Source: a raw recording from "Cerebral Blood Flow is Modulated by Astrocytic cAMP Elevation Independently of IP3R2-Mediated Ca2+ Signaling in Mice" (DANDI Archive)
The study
The authors ask whether raising cAMP in mouse cortical astrocytes changes blood vessel diameter, and whether this needs calcium release through the IP3 receptor type 2 (IP3R2). Astrocytes express bPAC, a bacterial enzyme that makes cAMP under blue light, delivered by AAV.

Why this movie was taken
It is one of many recordings comparing IP3R2 knockout and wild-type mice; it was not chosen for what it shows and may be uneventful. An awake male knockout, 14 weeks old, is filmed over somatosensory cortex from above with a one-photon macroscope. A red astrocytic calcium indicator brightens as calcium rises; vessels are dark and single cells are not resolved. Left: fluorescence (fixed contrast, gamma 0.7). Right: smoothed change from the first 14 s (mid-grey none, white brighter, black dimmer; -20% to +20%). Blue light is on from 14.2 to 15.2 s; the even flash then is light leaking into the camera. The clip is an excerpt, 0 to 89.4 s, 150 frames about 0.6 s apart, each averaging 3 raw frames. Motion and bleaching are uncorrected; blood volume, movement and bleaching also alter brightness. Scale not recorded; the view may be rotated or mirrored.

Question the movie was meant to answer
Without IP3R2, does the astrocyte calcium signal change after the blue-light pulse and, if so, when, where and in which direction?

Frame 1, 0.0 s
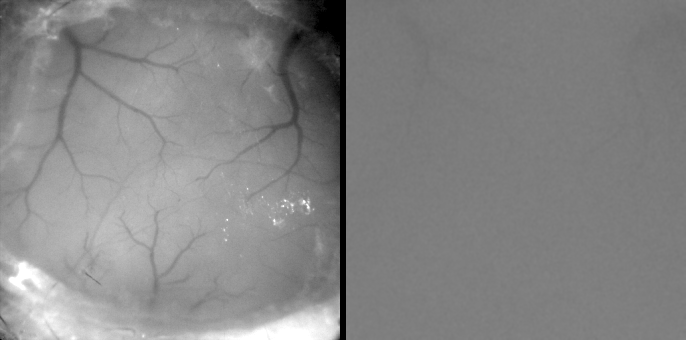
The astrocytes of this awake mouse's somatosensory cortex are at rest, before any light pulse. They tile the cortex, contact synapses with fine processes and wrap vessels with endfeet, so they can sense neuronal activity and influence vessel tone. Their calcium indicator gives the diffuse glow between the branching surface vessels, which look dark because blood absorbs light. The glow pools many cells and their processes. The cluster of bright specks near one vessel tree could be strongly labelled cells or indicator aggregates, but this frame cannot tell which.

In wild-type astrocytes, Gq-coupled receptors such as those for noradrenaline generate IP3, which opens IP3R2 on the endoplasmic reticulum and releases calcium. This knockout lacks that main route, though other work finds residual calcium signals, probably from entry across the plasma membrane, mitochondria or other stores. Blue light will make bPAC produce cAMP, which can act through PKA and Epac. The test is whether cAMP can still shift calcium without IP3R2.

For now, the change map is almost uniformly mid-grey, so no calcium event stands out. The faint darkening along the large vessels probably reflects slight differences in blood volume or brain position from the baseline average rather than astrocyte calcium.

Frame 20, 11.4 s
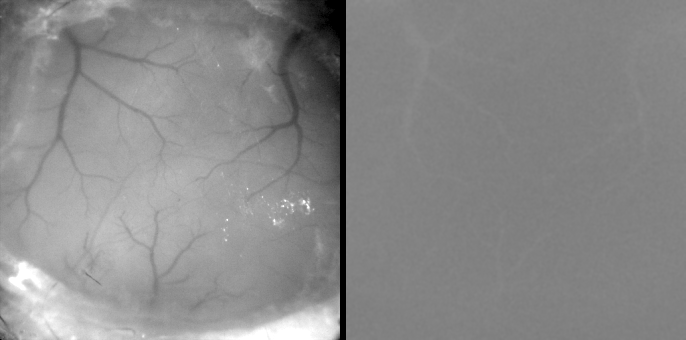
The astrocytes stay at their resting calcium level through this pre-pulse stretch, while the cortical circulation fluctuates slightly around them. The vascular trees are faintly darker than baseline in the first few seconds, lighter near 6 s, slightly dark again near 7.8 s and light at 11.4 s. The tissue between them shifts only slightly, without a local hotspot or spreading wave.

Because blood absorbs the indicator's light, the vessels probably hold a little more blood when they darken and less when they lighten. Spontaneous vasomotion and arousal-linked changes in vessel tone are known to do this in awake mice. Small brain movements or focus shifts could also contribute, especially to the thin light line along a single vessel near 9.6 s. Endfoot calcium cannot be separated from these effects here.

The reversals in sign argue against steady bleaching as their cause. They set the background that any calcium response to cAMP must exceed.

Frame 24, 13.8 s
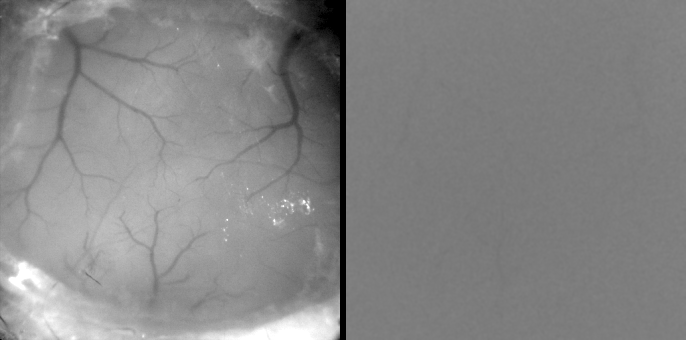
The astrocytes reach the end of the baseline without a calcium event that stands out, while the circulation goes through one more small swing. The vessel trees are lightest against baseline at 12.0 s and still faintly light at 12.6 s, break into a mixture of light and thin dark lines at 13.2 s, and are faintly darker than baseline at 13.8 s. The tissue between them is about 1% bright at 12.0 and 12.6 s, then dims broadly to just below baseline by 13.8 s, with no focus or moving front.

Vessels and tissue dimming together would fit a small rise in blood volume, with the surface vessels and the unresolved capillaries absorbing more light. A slight fall in astrocyte calcium could also dim the tissue, but would not by itself explain the vessel pattern. The thin dark line along one vessel at 13.2 s may instead be a tiny brain shift.

The blue pulse has not yet begun, so bPAC-driven cAMP cannot be the cause. A response to it would need to outlast or exceed these swings of a few seconds.

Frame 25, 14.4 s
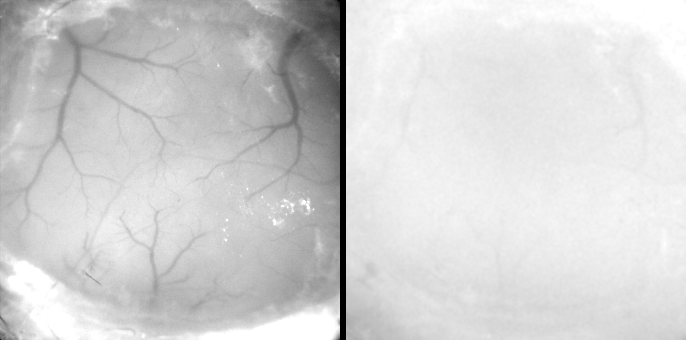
The astrocytes are now under blue light, so their bPAC is probably switching on and converting ATP to cAMP, although neither the enzyme nor cAMP is visible here. Their calcium cannot be read during the pulse: the whole field jumps at once, including the margins beyond the exposed cortex, which fits light leaking into the camera rather than a response spreading through cells. The vessels brighten less than the tissue around them, probably because haemoglobin absorbs blue light strongly, so this pattern need not mean that they dilated.

In other work, bPAC makes cAMP within seconds and stays active for roughly ten seconds or more after illumination, so PKA and Epac signalling could outlast this pulse. The real test in these IP3R2-lacking cells begins once the light is off. Even then, a brief residual glow would need caution, because blue light can itself photoactivate some red calcium indicators.

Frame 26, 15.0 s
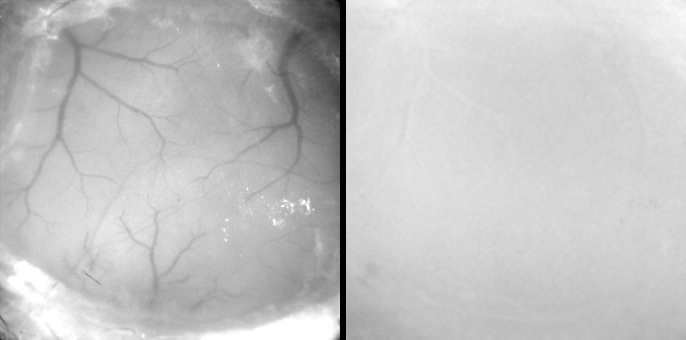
The astrocytes' bPAC has now had most of its blue-light pulse, so cAMP is probably building up, but their calcium still cannot be read cleanly. The glow falls across cortex and margins together, which fits a frame average catching less of the light leak as the pulse ends. The fall is uneven, however: about 30% at the lower margin but only about 16% in the tissue around and below the first vessel tree. A rise in the indicator may therefore already be developing there beneath the leak, although blue-light photoactivation of the indicator or uneven leak could look the same. The bright specks rise proportionally less than their surroundings, as expected when leaked light is added to an already bright object.

One vessel tree now has thin light lines along its branches, with a darker stretch beside its trunk, whereas these vessels were mostly darker than the tissue at 14.4 s. This reversal weakens my earlier explanation that haemoglobin absorption alone made vessels brighten less. A tiny brain shift fits the paired light and dark edges, perhaps with a slight change in blood volume. It is too brief and confounded to call cAMP-driven constriction.

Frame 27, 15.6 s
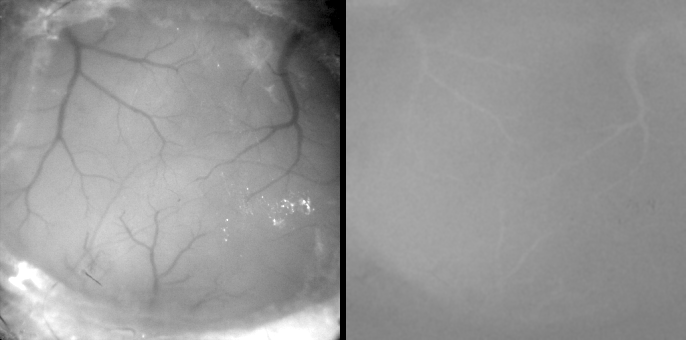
The astrocytes can be read again now that the blue light is off, and their indicator is clearly above baseline: by about 5 to 6% around and below the first vessel tree and 2 to 3% toward the right-hand tree, against swings of about 1% before the pulse. The lower margin beside the first tree stays near baseline. Leaked light had lifted the margins too, so this remainder is probably not leak. It could be an early calcium rise through a route that does not need IP3R2, although blue-light photoactivation of the indicator would look similar in a single frame. No focus or travelling wave appears.

The branches of several vessel trees are now lighter than the tissue. Because they run in different directions, a single sideways brain shift explains this less well than I suggested at 15.0 s. A brief fall in surface blood volume fits better, but similar lightening at 12.0 s came with only about 1% of tissue brightening, so blood probably accounts for a small part of the rise. cAMP-driven constriction is not established; persistence would be the useful test.

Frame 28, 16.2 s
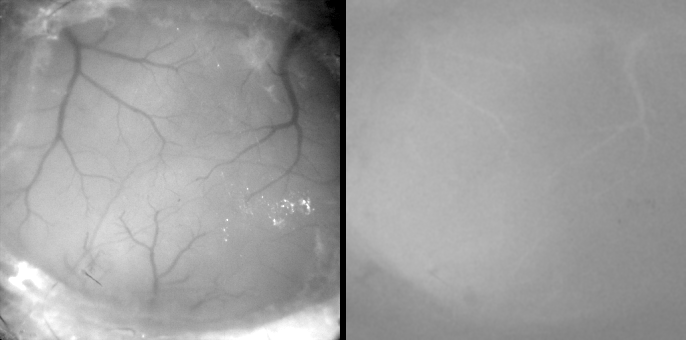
The astrocytes' calcium is probably well into a rise across the cortex, about a second after the pulse ended and despite the lack of IP3R2. Their indicator signal has grown since 15.6 s rather than fading, to about 8% around and below the first vessel tree and 4% near the right-hand tree, while the adjoining lower margin lags far behind. Growth in the dark rules out a leftover of leaked light. It also argues against decaying photoactivation: the red indicator R-GECO1 loses its blue-light activation with a half-life of under a second (PMC3586699), though the indicator here may differ. The gain is broad and graded, reached in step across the cortex with no focus or moving front, as if many cells were changing together; uneven expression or blue-light delivery could explain the stronger side.

The light lines along the lower vessels have largely merged into the brightening tissue, while those on the upper trees persist faintly. The vessels are no lighter than in their swings before the pulse, so surface blood volume explains little of this gain, though extra emptying of capillaries alone cannot be excluded. If calcium is rising, cAMP may be promoting entry or release from another store, but the route is a guess.

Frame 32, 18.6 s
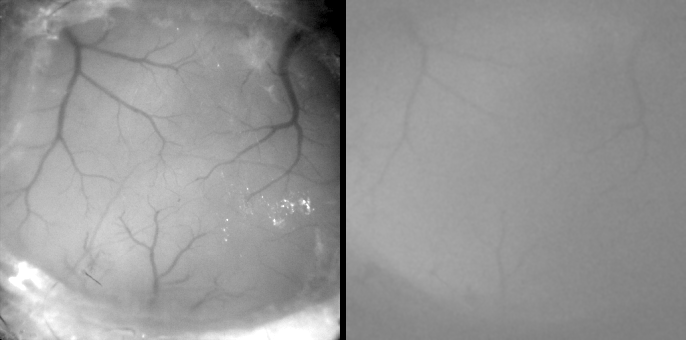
The astrocytes' apparent calcium rise levels off at about 16.2 to 16.8 s and then partly declines, while the surface vessels swing the other way. The tissue around the first vessel tree is still about 5 to 6% above baseline at 18.6 s, and that near the right-hand tree about 2%, with no front crossing the cortex.

The light lines along the upper trees fade by 16.8 s. From 17.4 s several trees turn darker than the surrounding tissue, most clearly at 18.0 to 18.6 s. This suggests that the vessels are refilling or dilating, and more capillary blood would also dim the tissue. Their darkness is probably exaggerated by the brightened tissue around them, so it cannot be ranked against the milder dark phases before the pulse.

Blood volume may therefore shape part of this decline, but it is a poor explanation for the rise itself. The tissue stays several times brighter than in any baseline swing even while the vessels look dark, when extra blood should dim it. A brief calcium increase remains the better reading. The vessel swing could follow cAMP signalling or arousal from the flash, but the vessels were already swinging before the pulse.

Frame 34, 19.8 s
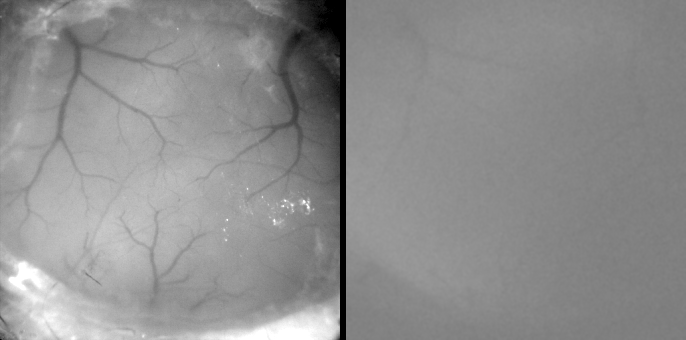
The astrocytes' signal keeps returning toward rest about 4 to 5 seconds after the pulse, with no second rise. The cortex dims broadly, most between 19.2 and 19.8 s, when every part has fallen below half its peak. It is now close to baseline around the right-hand vessel tree but still about 3% above it around the first tree, with no front or focus.

The surface vessels do not follow the same course. By 19.2 s the dark lines along the lower and right-hand trees have faded strongly, and only faint traces, clearest on the first tree, remain at 19.8 s. The surface vessels have therefore probably lost some of their extra blood while the tissue was still dimming. Rising surface blood volume thus explains the decline poorly, although capillaries could lag behind surface vessels.

Falling astrocyte calcium, as pumps clear it, fits better. The vessels' dark phase lasted only about two to three seconds, so it does not establish a sustained cAMP-driven dilation.

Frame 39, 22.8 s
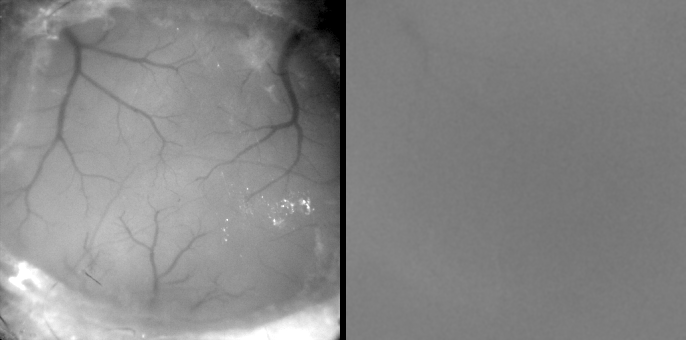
The astrocytes' signal completes its return to rest about 7 to 8 seconds after the pulse, but in two stages. From 20.4 to 21.6 s the tissue around the first vessel tree holds slightly above baseline, and the vessels nearly vanish into it. Between 21.6 and 22.8 s the cortex dims broadly, ending near baseline on that side and slightly below it across the centre and toward the right-hand tree. The lower margin, which never shared much of the rise, no longer stands out from the cortex.

This pause and renewed fall fit poorly with the smooth calcium clearance I favoured at 19.8 s. The trunk of the first tree darkens faintly again as the tissue dims, so a small rise in blood volume probably adds to the last step, as in the similar dip before the pulse. The slight undershoot is therefore not good evidence that calcium fell below rest. If the early rise was calcium, it was brief and has left no sustained elevation so far.

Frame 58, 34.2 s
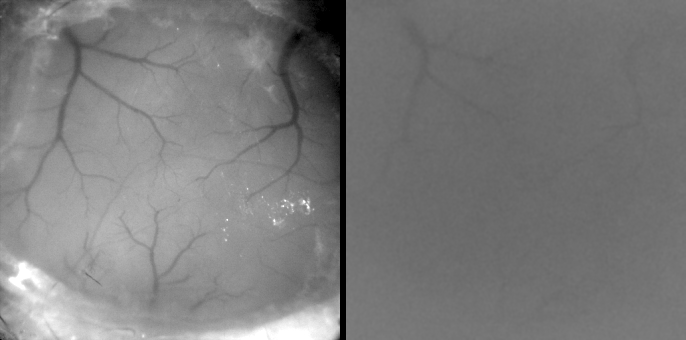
The astrocytes show no second calcium rise between about 8 and 19 seconds after the pulse; instead their cortex settles below its starting brightness. Most of the dimming is complete by 26 to 29 s, when the tissue levels off about 2 to 3% below baseline, strongest through the centre, while the large vessels change little and some branches even look faintly lighter. The brief rise in blood volume I suggested at 22.8 s is therefore too short-lived to explain the whole undershoot. Steady bleaching also fits poorly, because the tissue showed no downward drift before the pulse and the fall stops within seconds. Calcium below rest, perhaps through a cAMP effect, or more capillary blood remains possible.

The circulation then swings quickly. All three main vessel trees lighten at 32.4 s, as the tissue partly recovers, then the two upper trees turn dark by 34.2 s as the whole field dims, margins included. Less and then more blood, probably from spontaneous or arousal-linked changes in vessel tone, fits this shared reversal, although brain movement could contribute. The last step is therefore weak evidence of falling astrocyte calcium.

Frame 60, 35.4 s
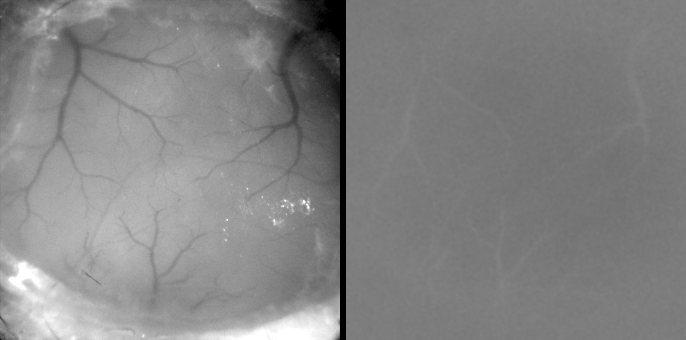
The cortical circulation reverses again within 1.2 s, while the astrocytes give no sign of a distinct calcium event. The dark lines along the two upper vessel trees almost vanish by 34.8 s, and by 35.4 s all three main trees are lighter than the surrounding tissue. The whole field brightens slightly as well, margins included, so this small recovery is not good evidence that astrocyte calcium rose.

Less blood in the surface vessels fits the light lines. However, the trees have gone from light at 32.4 s to dark and back in about 3 s, faster than typical slow vasomotion, so I leaned too readily on vessel tone at 34.2 s. Brain movement, or breathing and heartbeat undersampled by the camera, could contribute.

The tissue across the centre and toward the right-hand tree stays below baseline even with the vessels light. Surface blood volume therefore does not explain this slower dimming; bleaching, capillary blood or lower astrocyte calcium remain possible.

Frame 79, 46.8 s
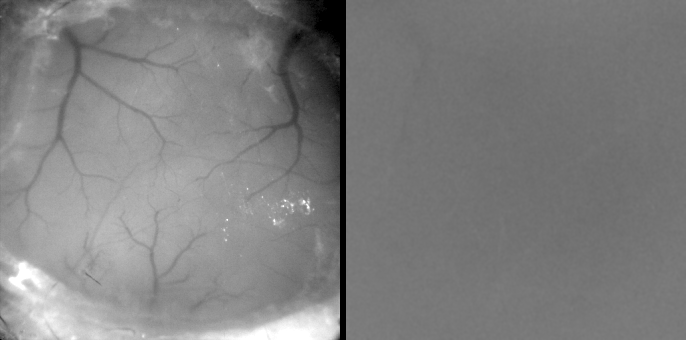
The cortical circulation swings repeatedly, while the astrocytes show no separate calcium event 20 to 32 seconds after the pulse. The vessel trees stay light to 36.0 s, and the first tree is dark from 37.2 to 39.0 s. All three trees are light again at 40.2 s, the first tree is dark at 41.4 to 42.0 s, and all three are clearly light once more at 43.2 s before nearly vanishing by 45.0 s. Light phases only about 3 to 5 seconds apart are faster than the typical 0.1 Hz peak of vasomotion in awake mice (PMC12361817), so arousal-linked changes, breathing or heartbeat undersampled by the camera may contribute. The three trees rise and fall almost in step, which points to a shared influence rather than separate local vessels.

The tissue follows the vessels, dimming and recovering broadly by about 2%, margins included, so blood volume or movement explains these steps more readily than calcium. At 46.8 s the first trunk is faintly dark while parts of the other trees are faintly light, so the residual pattern is not one uniform blood change.

The centre and right stay below baseline in their dim phases, but nearly recover in the light ones, to about 1% below at 43.2 s. Steady bleaching alone therefore fits poorly; lower calcium remains unproven.

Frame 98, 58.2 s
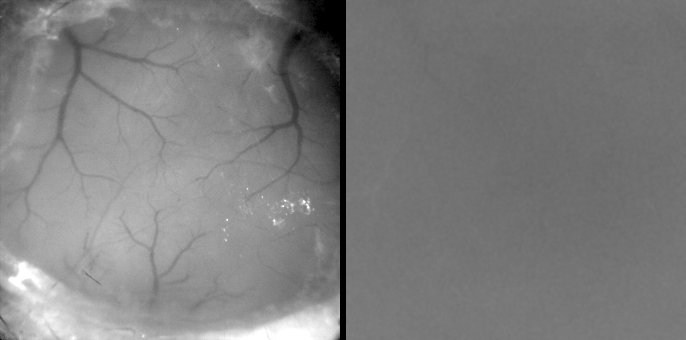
The astrocytes show no separate calcium event 32 to 43 seconds after the pulse, while the circulation settles into smaller, quick swings. The first vessel tree's trunk is dark at 48.0 to 48.6 s, again at 53.4 s and again at 56.4 s, and nearly matches the tissue at 49.8, 52.2 and 55.2 s. These swings come about every 3 seconds, so they do not support a slow vasomotion cycle. The other two trees dip and recover by a similar amount at many of the same moments, but from a slightly lighter resting level, so they rarely look darker than baseline. The swing is therefore not clearly local to the first tree. At 58.2 s its upper trunk keeps a thin dark line while a lower branch is faintly light, a mixture that a small brain shift explains better than uniform filling.

The tissue dims most at 48.6 s, to 3 to 4% below baseline, then fluctuates by about 1%. The centre and right stay about 3% below baseline without clearly deepening. This plateau could reflect a lasting change in capillary blood; with cAMP unseen and probably past its peak, it is weak evidence of lowered calcium.

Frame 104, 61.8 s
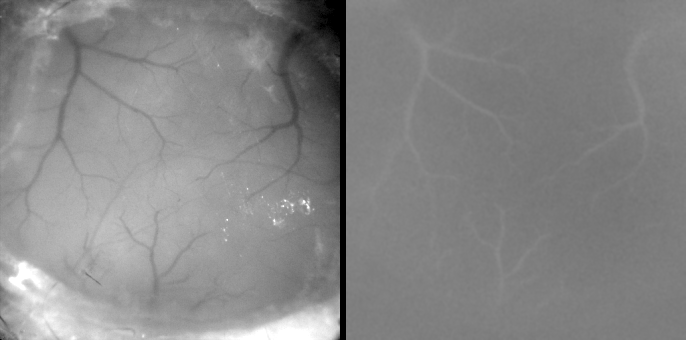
The cortical circulation shifts toward less surface blood about 45 to 47 seconds after the pulse, while the astrocytes show no calcium event that can be separated from it. The first vessel tree has all but lost its residual pattern by 60.0 s. The brain then makes a brief, small sideways shift at 60.6 s, with brighter upper corners, as though the animal stirred. The first and right-hand trees begin to lighten together in that frame, the lower tree joins by 61.2 s, and all three stand out light by 61.8 s.

The shift is over by 61.2 s, yet the vessels go on lightening and the light bands fill branches running in several directions. Less surface blood, perhaps from constriction accompanying the movement or arousal, therefore fits better than displacement, although a focus change remains possible.

The tissue brightens modestly and broadly with the vessels, by 1 to 2% and margins included, as less capillary blood would predict. The centre and right remain about 1% below baseline, so their offset shrinks with the vessels but does not vanish.

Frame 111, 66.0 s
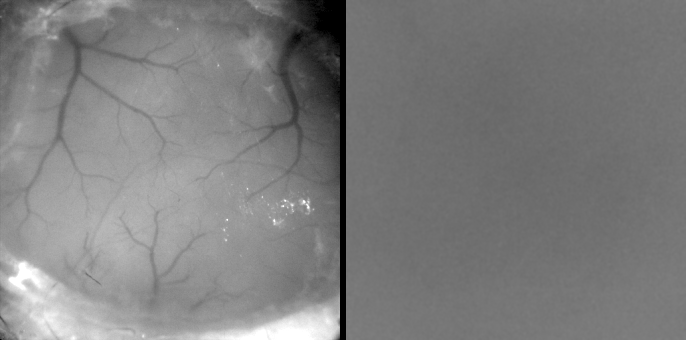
The cortical circulation refills after its brief low in surface blood, while the astrocytes show no separate calcium event 47 to 51 seconds after the pulse. The first and lower vessel trees lose most of their light pattern by 63.0 s, and the first trunk turns faintly dark at 63.6 s while its branches are still faintly light. The right-hand tree stays faintly light until 64.8 s and matches the tissue by 65.4 s. Since the first and right-hand trees lightened together, this slower return suggests that they regained tone or refilled at different rates, which whole-brain movement explains poorly.

The tissue dims with the refilling, then dims further from 64.8 to 66.0 s, when the vessels barely stand out. Surface vessels alone do not explain that last step. More capillary blood could, but the margins dim too, so a field-wide effect such as a small focus change is also plausible. It is weak evidence that astrocyte calcium fell.

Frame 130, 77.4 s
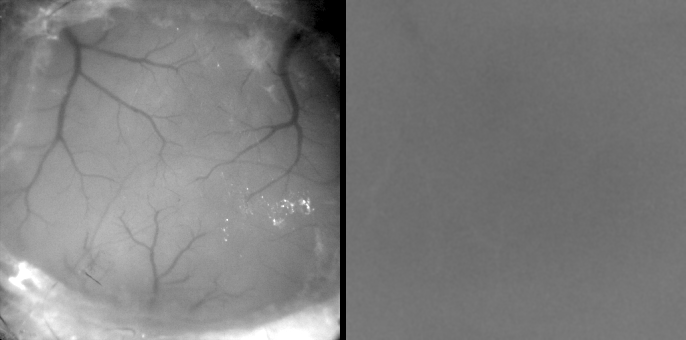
The astrocytes show no separate calcium event 51 to 62 seconds after the pulse, while the cortical circulation keeps fluctuating around them. The first vessel tree's trunk turns dark by 67.8 s and fades by 69.6 s, when the right-hand and lower trees are faintly light. All three trees are light around 73.2 to 74.4 s, then the first trunk is faintly dark from 75.6 s and the right-hand trunk joins it by 76.8 s. By 77.4 s the first trunk's upper part stays faintly dark while its lower branches are faintly light, a mixture that a small brain shift or uneven filling could produce.

The light phase near 73.8 s fits briefly lower surface blood volume, and this time no brain shift accompanies it. The tissue barely brightens with it, so surface vessels and the tissue between them are not tightly coupled here. Its irregular timing suggests that arousal is mixed with vasomotion.

The centre and right stay about 3% below baseline even at 73.8 s and reach about 4% below at 76.8 s, while vessels are dark. This slight deepening fits more capillary blood, slow bleaching or lower calcium and does not separate them.

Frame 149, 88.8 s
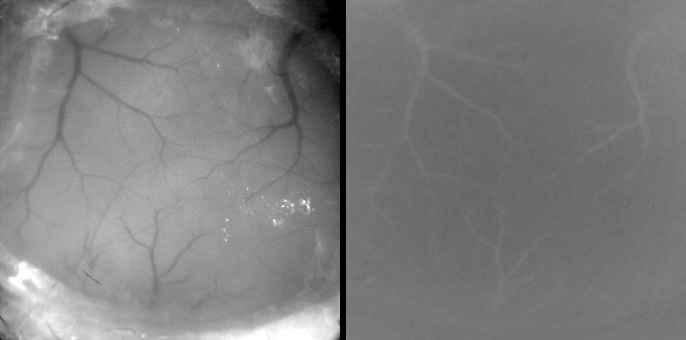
The astrocytes show no separate calcium event 62 to 74 seconds after the pulse, while the vessels stay fairly quiet and then change abruptly. The first trunk is faintly dark at 79.2 to 79.8 s and more clearly at 83.4 to 84.6 s, and the right-hand tree is faintly light at 81.0 s. The tissue sinks to its dimmest at 85.2 s, 4 to 5% below baseline, with almost no vessel pattern, so surface blood does not explain that dip.

At 87.6 s the brain shifts slightly, bright specks acquire paired light and dark edges, and the two upper trees suddenly turn light as the tissue and upper margin brighten. This partly reverses at 88.2 s, then all three trees are clearly light at 88.8 s while the tissue stays dim. The animal probably stirred, so movement or defocus accounts for some of the first jump. The later lightening, spread along branches in many directions, fits lower surface blood volume better, as in the similar sequence near 61 s.

The centre remains about 3% below baseline, cause unresolved. The only candidate calcium response in these IP3R2-lacking astrocytes is still the brief, broad rise just after the pulse; one trial cannot confirm it.

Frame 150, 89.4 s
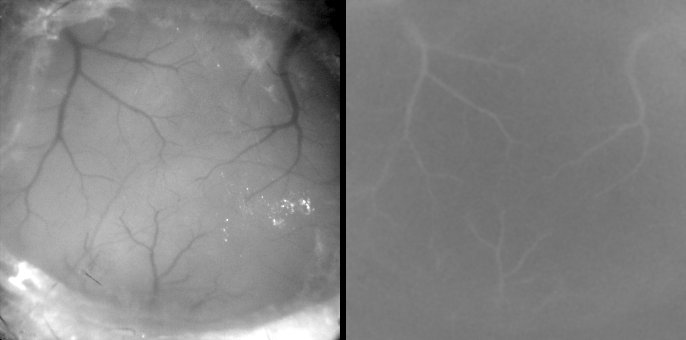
The cortical circulation holds its low-blood state into the last frame, and the astrocytes still show no separate calcium event 74 seconds after the pulse. All three vessel trees stay light, and the bands along the first tree look slightly broader and reach a few more fine branches. The paired marks at the bright specks have largely gone while the vessels remain light, so displacement alone does not explain them. Lower surface blood volume, perhaps from constriction after the animal stirred, fits better, though a focus change remains possible.

The tissue brightens by about 1 to 1.5% broadly, margins included, which less capillary blood or a field-wide optical change explains more readily than rising calcium. The centre remains about 2% below baseline.

For these IP3R2-lacking astrocytes, this trial therefore offers one candidate response: a brief, broad brightening peaking about 1 to 2 seconds after the pulse. Repeated trials, no-bPAC controls and blood-volume correction would be needed to attribute it to cAMP-driven calcium.

